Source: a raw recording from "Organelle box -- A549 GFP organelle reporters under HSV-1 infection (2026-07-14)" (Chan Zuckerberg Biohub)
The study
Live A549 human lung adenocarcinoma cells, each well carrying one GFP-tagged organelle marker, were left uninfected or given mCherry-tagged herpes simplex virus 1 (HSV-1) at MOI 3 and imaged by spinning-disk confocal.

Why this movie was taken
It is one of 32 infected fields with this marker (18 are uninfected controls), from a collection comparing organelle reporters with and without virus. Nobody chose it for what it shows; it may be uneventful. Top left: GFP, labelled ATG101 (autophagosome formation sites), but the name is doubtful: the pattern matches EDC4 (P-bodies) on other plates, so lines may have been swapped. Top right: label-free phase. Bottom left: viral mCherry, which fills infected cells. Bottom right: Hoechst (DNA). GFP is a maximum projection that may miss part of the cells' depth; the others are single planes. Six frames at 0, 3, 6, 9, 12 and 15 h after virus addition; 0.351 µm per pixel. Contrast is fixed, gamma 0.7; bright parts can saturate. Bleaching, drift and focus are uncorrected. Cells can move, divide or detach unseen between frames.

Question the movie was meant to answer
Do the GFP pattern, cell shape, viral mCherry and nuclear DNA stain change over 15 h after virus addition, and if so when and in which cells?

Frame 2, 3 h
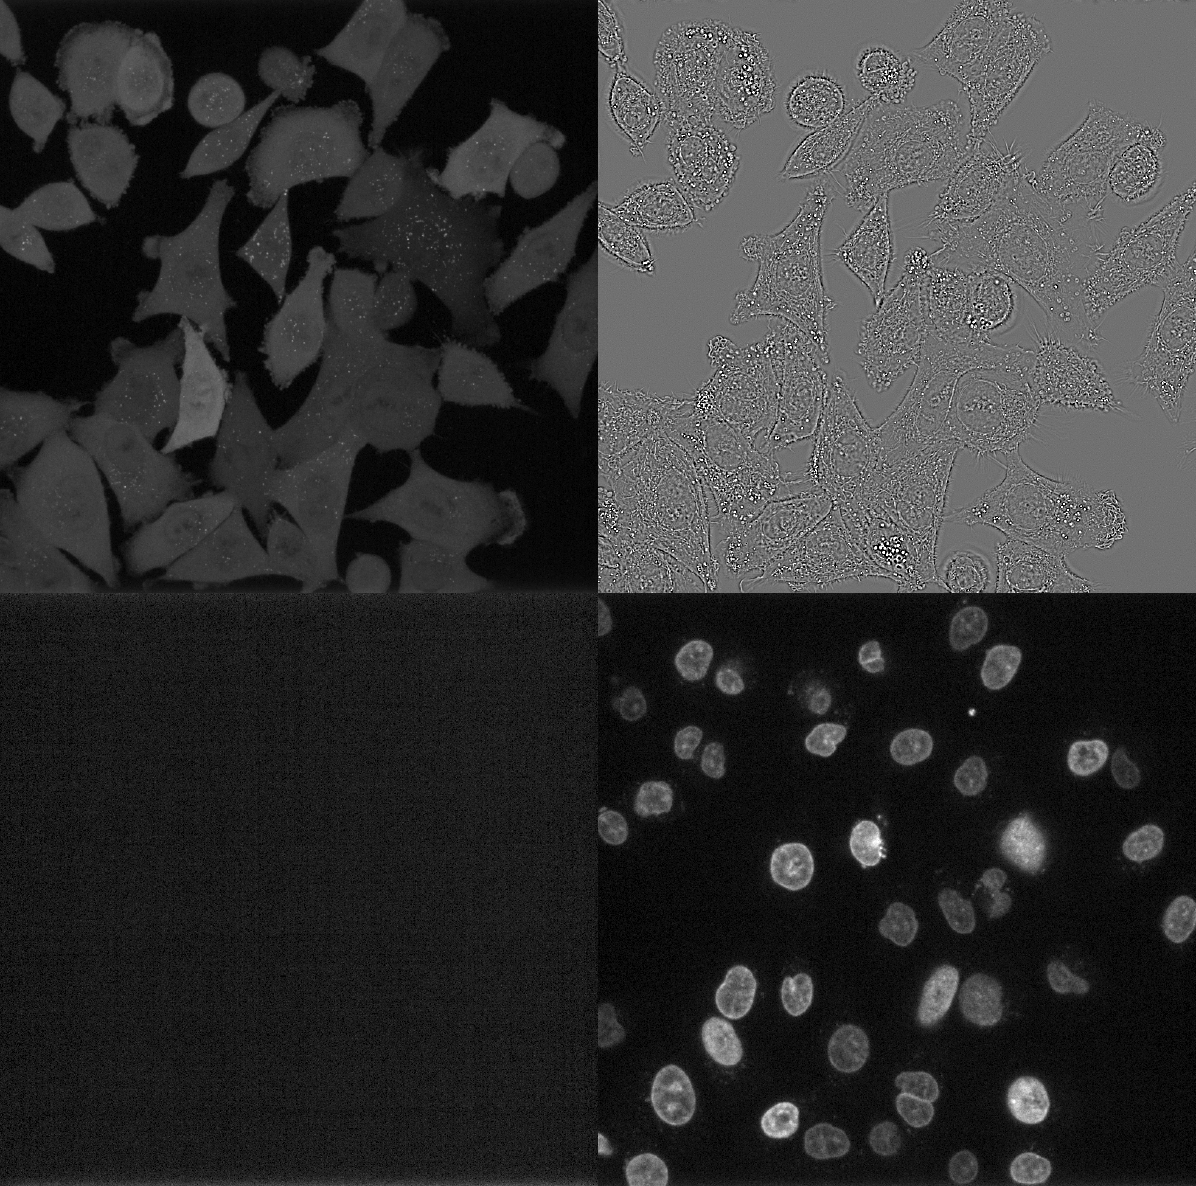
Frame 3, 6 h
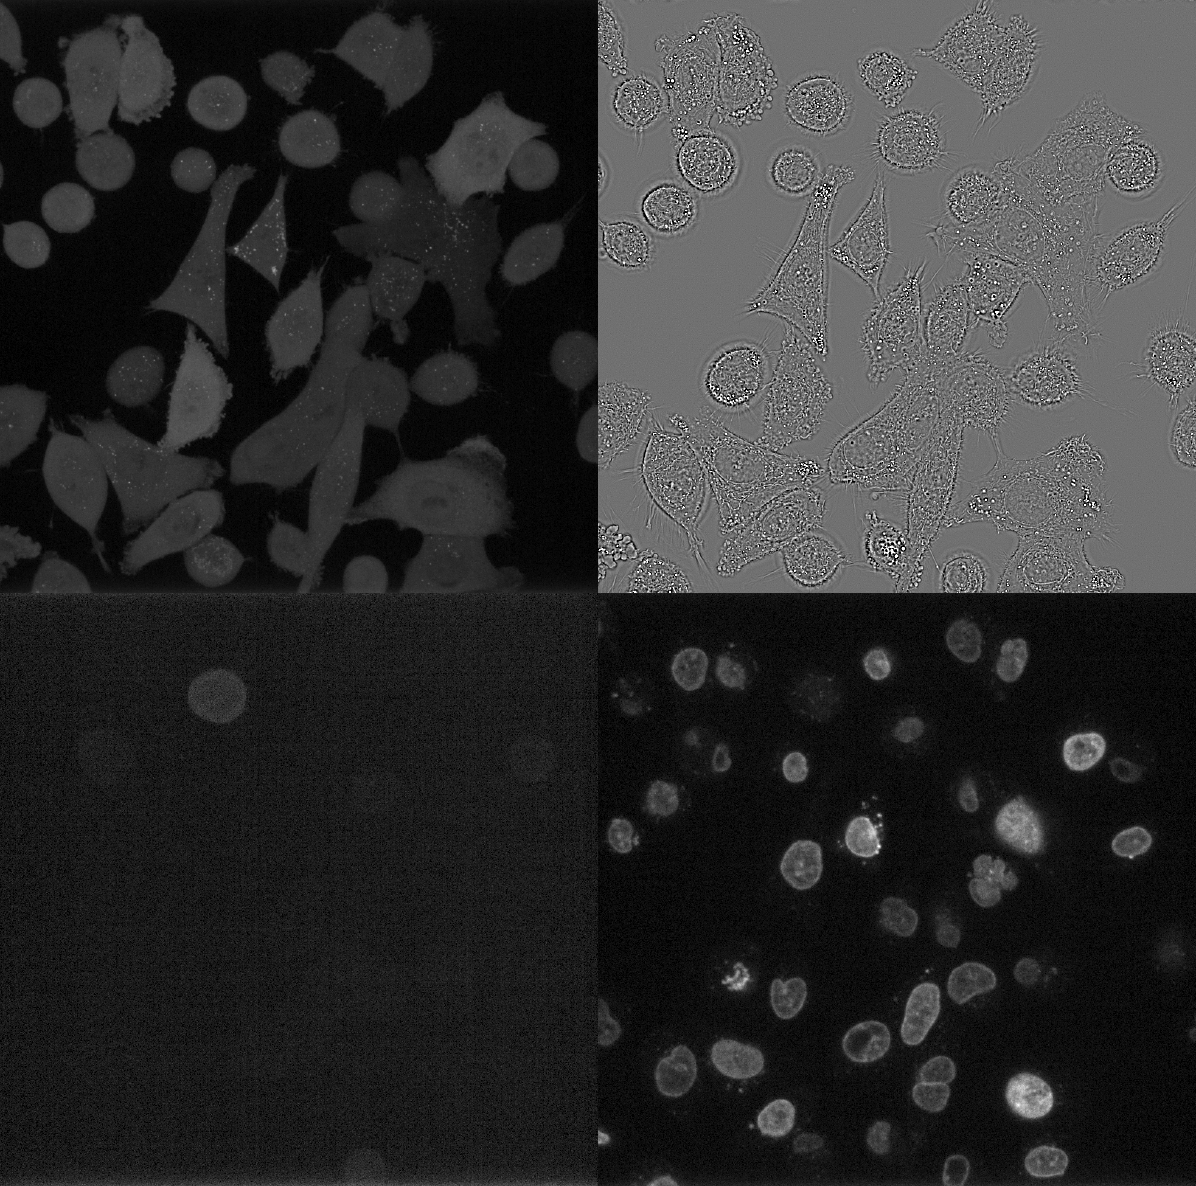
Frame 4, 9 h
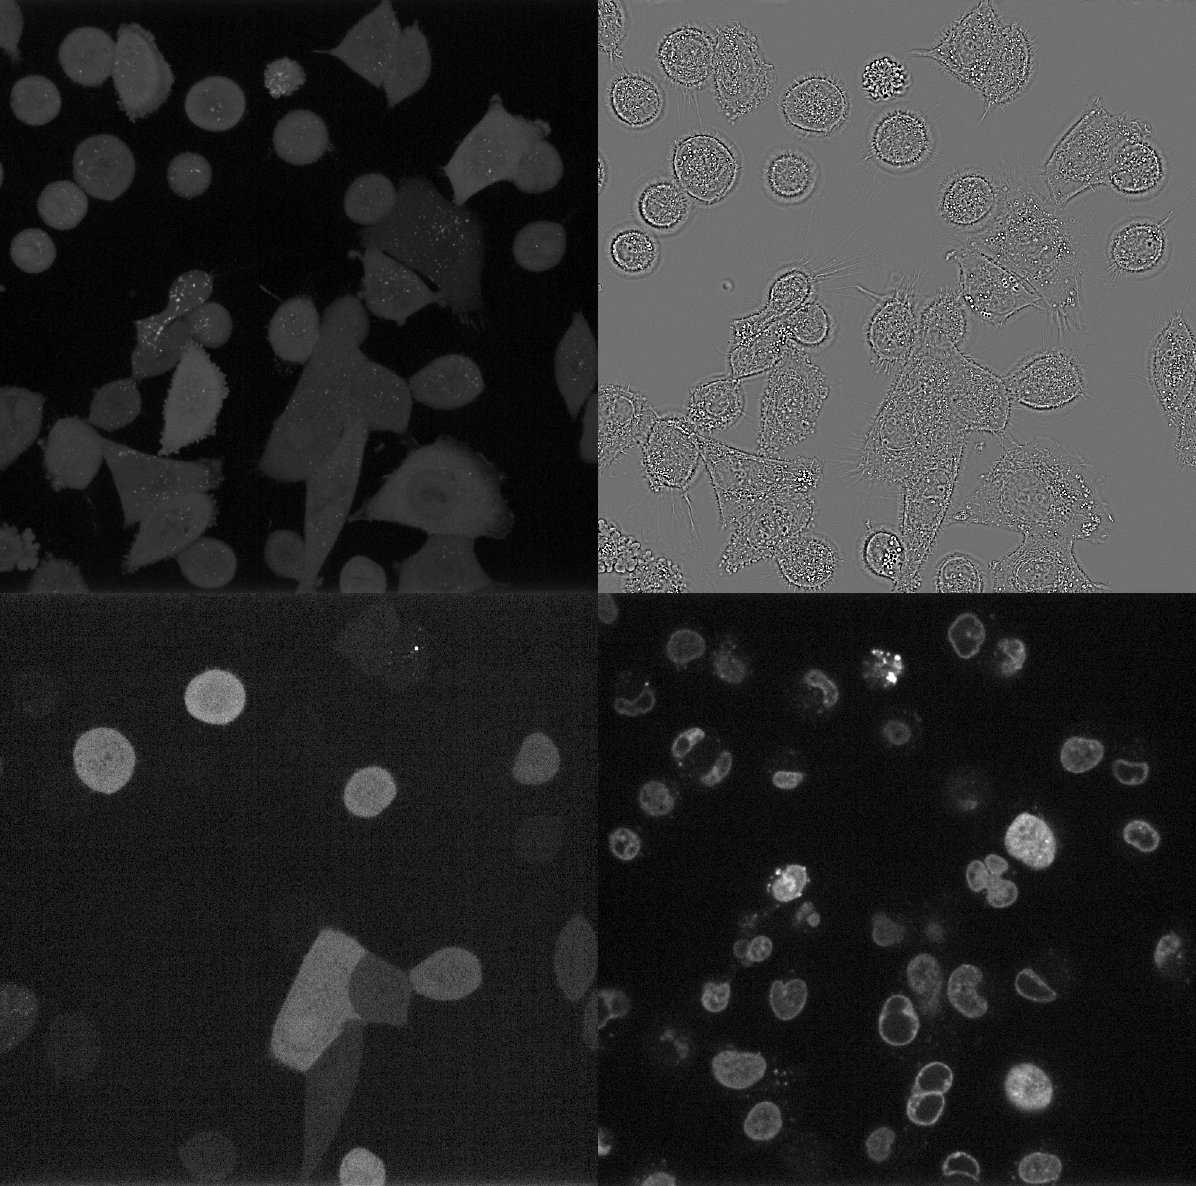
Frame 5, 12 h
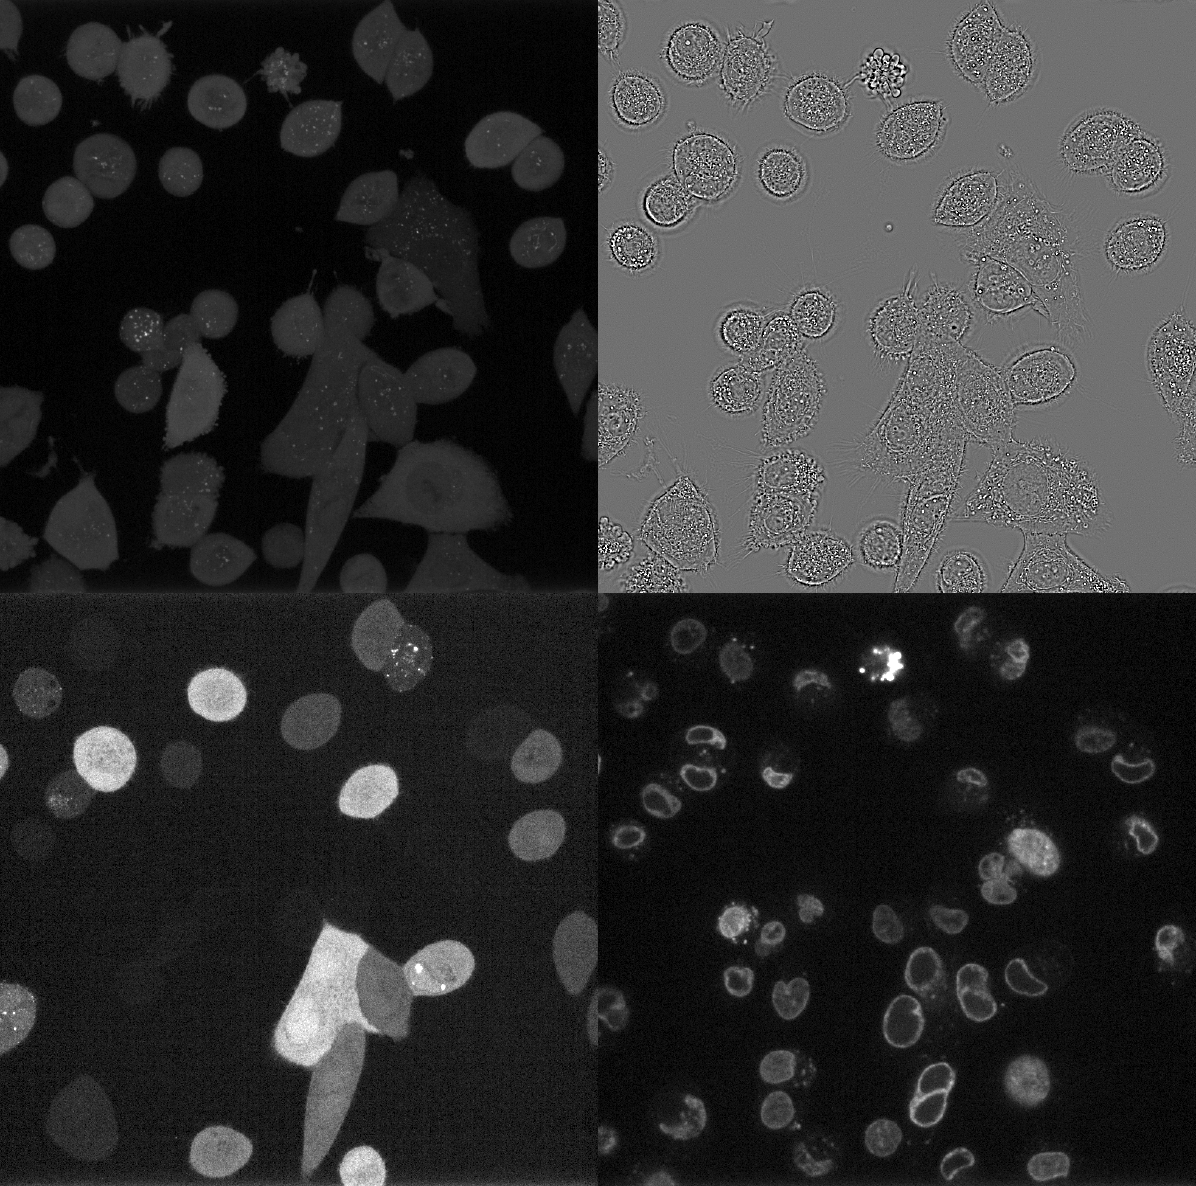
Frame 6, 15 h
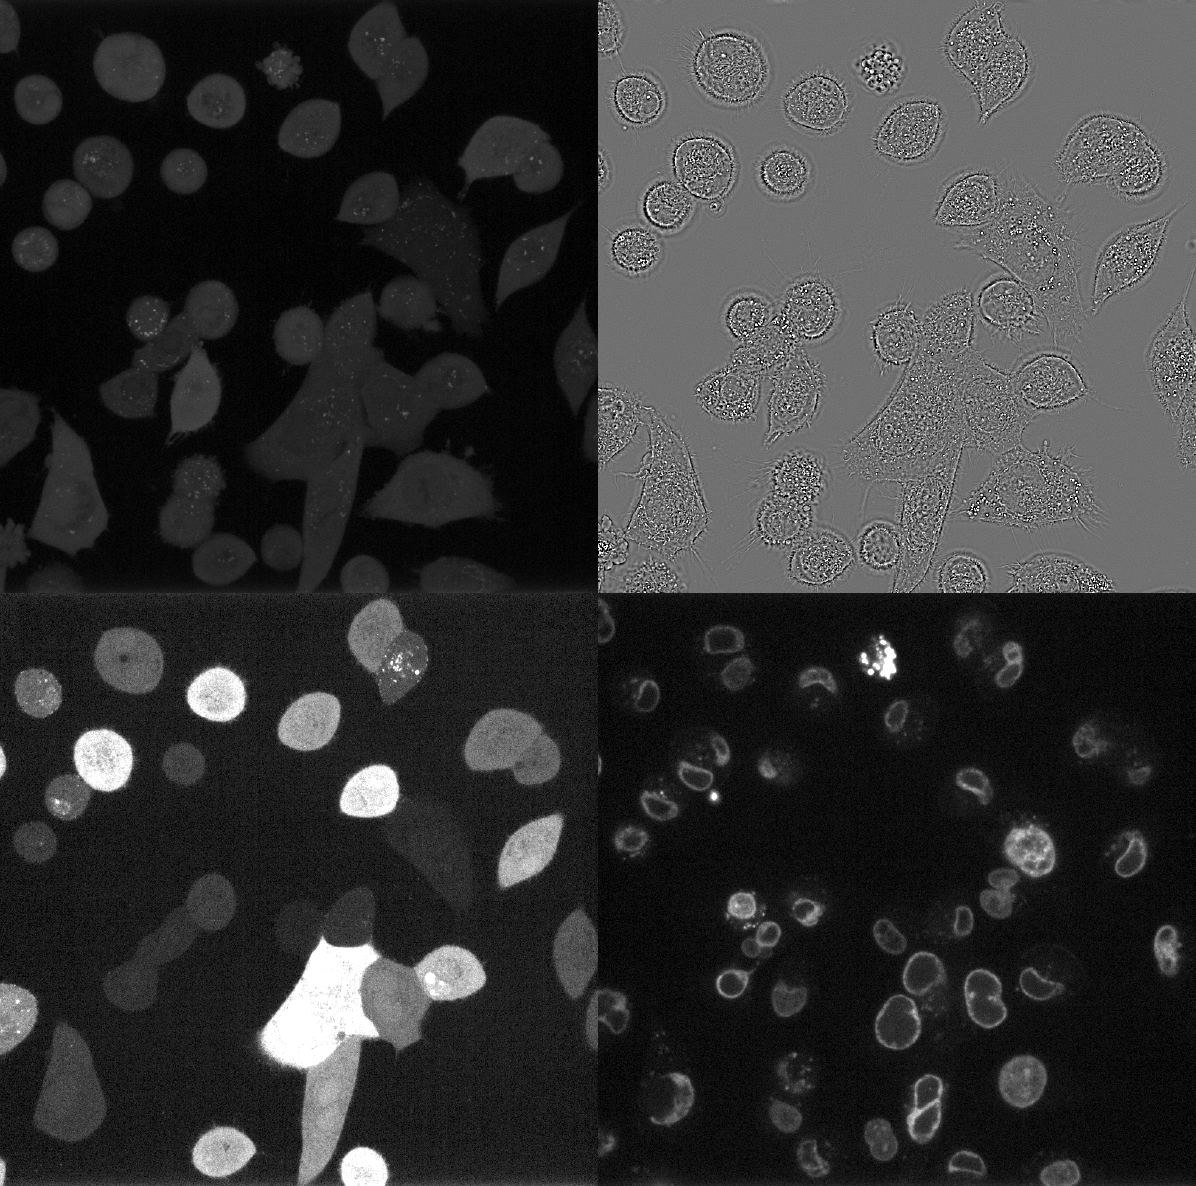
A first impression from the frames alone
Two nuclei in one continuous cytoplasm reach the rimmed state at different times. Seen: one nucleus is hollowing to a rim at 6 h while the other stays filled through 9 h and becomes a rim by 12 h, within a cytoplasm whose mCherry looks continuous. Established: replication compartments displace chromatin. Inference: if the cytoplasm is truly shared, viral proteins made there should reach both nuclei, so the lag points to a nucleus-intrinsic limit such as when or whether that nucleus received genomes. It is a natural internal control for whether rims follow local viral DNA or the general protein supply.

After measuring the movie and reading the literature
Fused infected cells keep nuclei out of step
In one herpes-infected cell with two nuclei, one nucleus hollowed out before the other, but earlier frames show two neighbouring cells that appear to have merged, so the lag is most simply left over from separate infections.

What could not be tested comes first: there is one Hoechst plane, no membrane label, no viral genome marker and a frame every 3 h. Fusion and its cause are inferred.

The claim concerns one cell. Its two nuclei read 0.25 and 0.64 on a hollowness ratio at 9 h and 0.27 and 0.23 at 12 h. The 9 h gap survives jitter (0.35-0.50); the 6 h gap does not reliably (0.02-0.46), although the image shows one nucleus hollowing and the other filled. The late nucleus is less sharp at 9 h. Blurring true rims to that sharpness gives only 0.30-0.36, so plain defocus is not enough, but a slice through the nucleus's top could still mimic it. The GFP projection cannot create the DNA rims, which come from single planes, but it could hide an overlap or a seam; the single-plane mCherry, without a step at 9-12 h, argues against that.

The first reader treated the cell as one shared cytoplasm from the start. At 0 h the nuclei lie in two bodies, with a seam on 6 of 6 cuts; at 3 h it is deep on 3 of 7; at 6 h 5 of 6 are nearly flat and one remains low. The simplest account is that two neighbours infected separately merged and their nuclei stayed out of step.

A second merged cell, in another well, agrees. In C3_13 one cell has faint mCherry at 6 h and its two partners have almost none. By 9 h mCherry and GFP are even across one body, GFP lying between the earlier values. One nucleus is hollowing (0.39-0.41), two are filled (0.87, 0.85), and they hollow to 0.24 and 0.48 by 12 h. So 2 of 2 merged cells found are out of step at 9 h. Of four resident binucleate cells, three could be scored: two stay in step, and the third has a discordant 12 h reading that I attribute to a poor fit but count against me. Also, 35% of nucleus pairs in a field differ this much, so the sample cannot show that merged and resident cells differ.

HSV-1 onset is known to vary by more than 3 h between cells (PMC5671993), the virus can fuse cells (PMC5962101), and rims accompany replication compartment growth (PMC6832731). The result follows from these. What is left as new is seeing unequal rim stages in two merged cells; my searches found no report of it. Whether shared viral proteins fail to hurry the late nucleus is untested.

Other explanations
1. First reader: an intrinsic nuclear limit in one shared cytoplasm. As a resident binucleate cell this is contradicted by two bodies at 0 h. A limit acting after merging is not excluded: about 15%.
2. Plane grazing the top of B at 9 h. For: B is less sharp, with a hazy tail. Against: plain blur matched to B gives 0.30-0.36, not 0.62; B filled at 6 h. C3_13's late nuclei are also somewhat less sharp (0.168-0.169 vs 0.204), so focus is not fully removed there either. About 15%.
3. Two unfused, overlapping cells. For: no membrane label, one 6 h cut still at 0.62. Against: no mCherry step, while true borders step by about twofold or more. About 10%.
4. Cell-cycle or DNA-content difference (B's integrated Hoechst about twice A's at 3 h, a check, though planes differ). May contribute; untested.
5. Nuclei swapped between frames: would not remove the 9 h difference. Under 5%.
The shares overlap and are judgements.

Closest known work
Nearest opened: PMC5671993 (passages read). Same: HSV-1 expression onset differs by more than 3 h between cells under the common protocol, enough to give this lag. Differs: single cells, expression onset rather than chromatin rims, no merged cells. Left as new: nuclei seen at different rim stages inside two merged cells.
PMC5962101 (passages read): HSV-1 syncytia at 12-18 h, with salubrinal or syncytial mutants; salubrinal-treated cells prefer infected partners. Differs: fixed scoring, no stage per nucleus in the passages read.
PMC6832731 (passages read): replication compartment growth and chromatin displacement to the edge are concurrent. Differs: no multinucleate cells in the passages read.
PMC5161387 (abstract only): expression correlates with the number of initiating genomes, per cell.
PMC7948757 and PMC13556964 (opened by term search): no relevant passage returned.

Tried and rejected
Area segmentation failed on touching or thin-rimmed nuclei, so ray-cast ratios with jitter replaced it. These also fail at times: main resident 15 h 0.31 vs 0.61, D3_4 12 h, C3_7 18 h 0.55 vs 0.41, and C3_13 left nucleus rising to 0.58 and 0.74 at 15-18 h.
A first C3_13 patch at 9 h (mCherry 19.2, GFP 10.9) was low and appears to lie over the cell edge; patches placed inside read 28.8-31.2 and 24.9-26.3.
GFP mixing and 6 h mCherry in the main pair: uninformative.

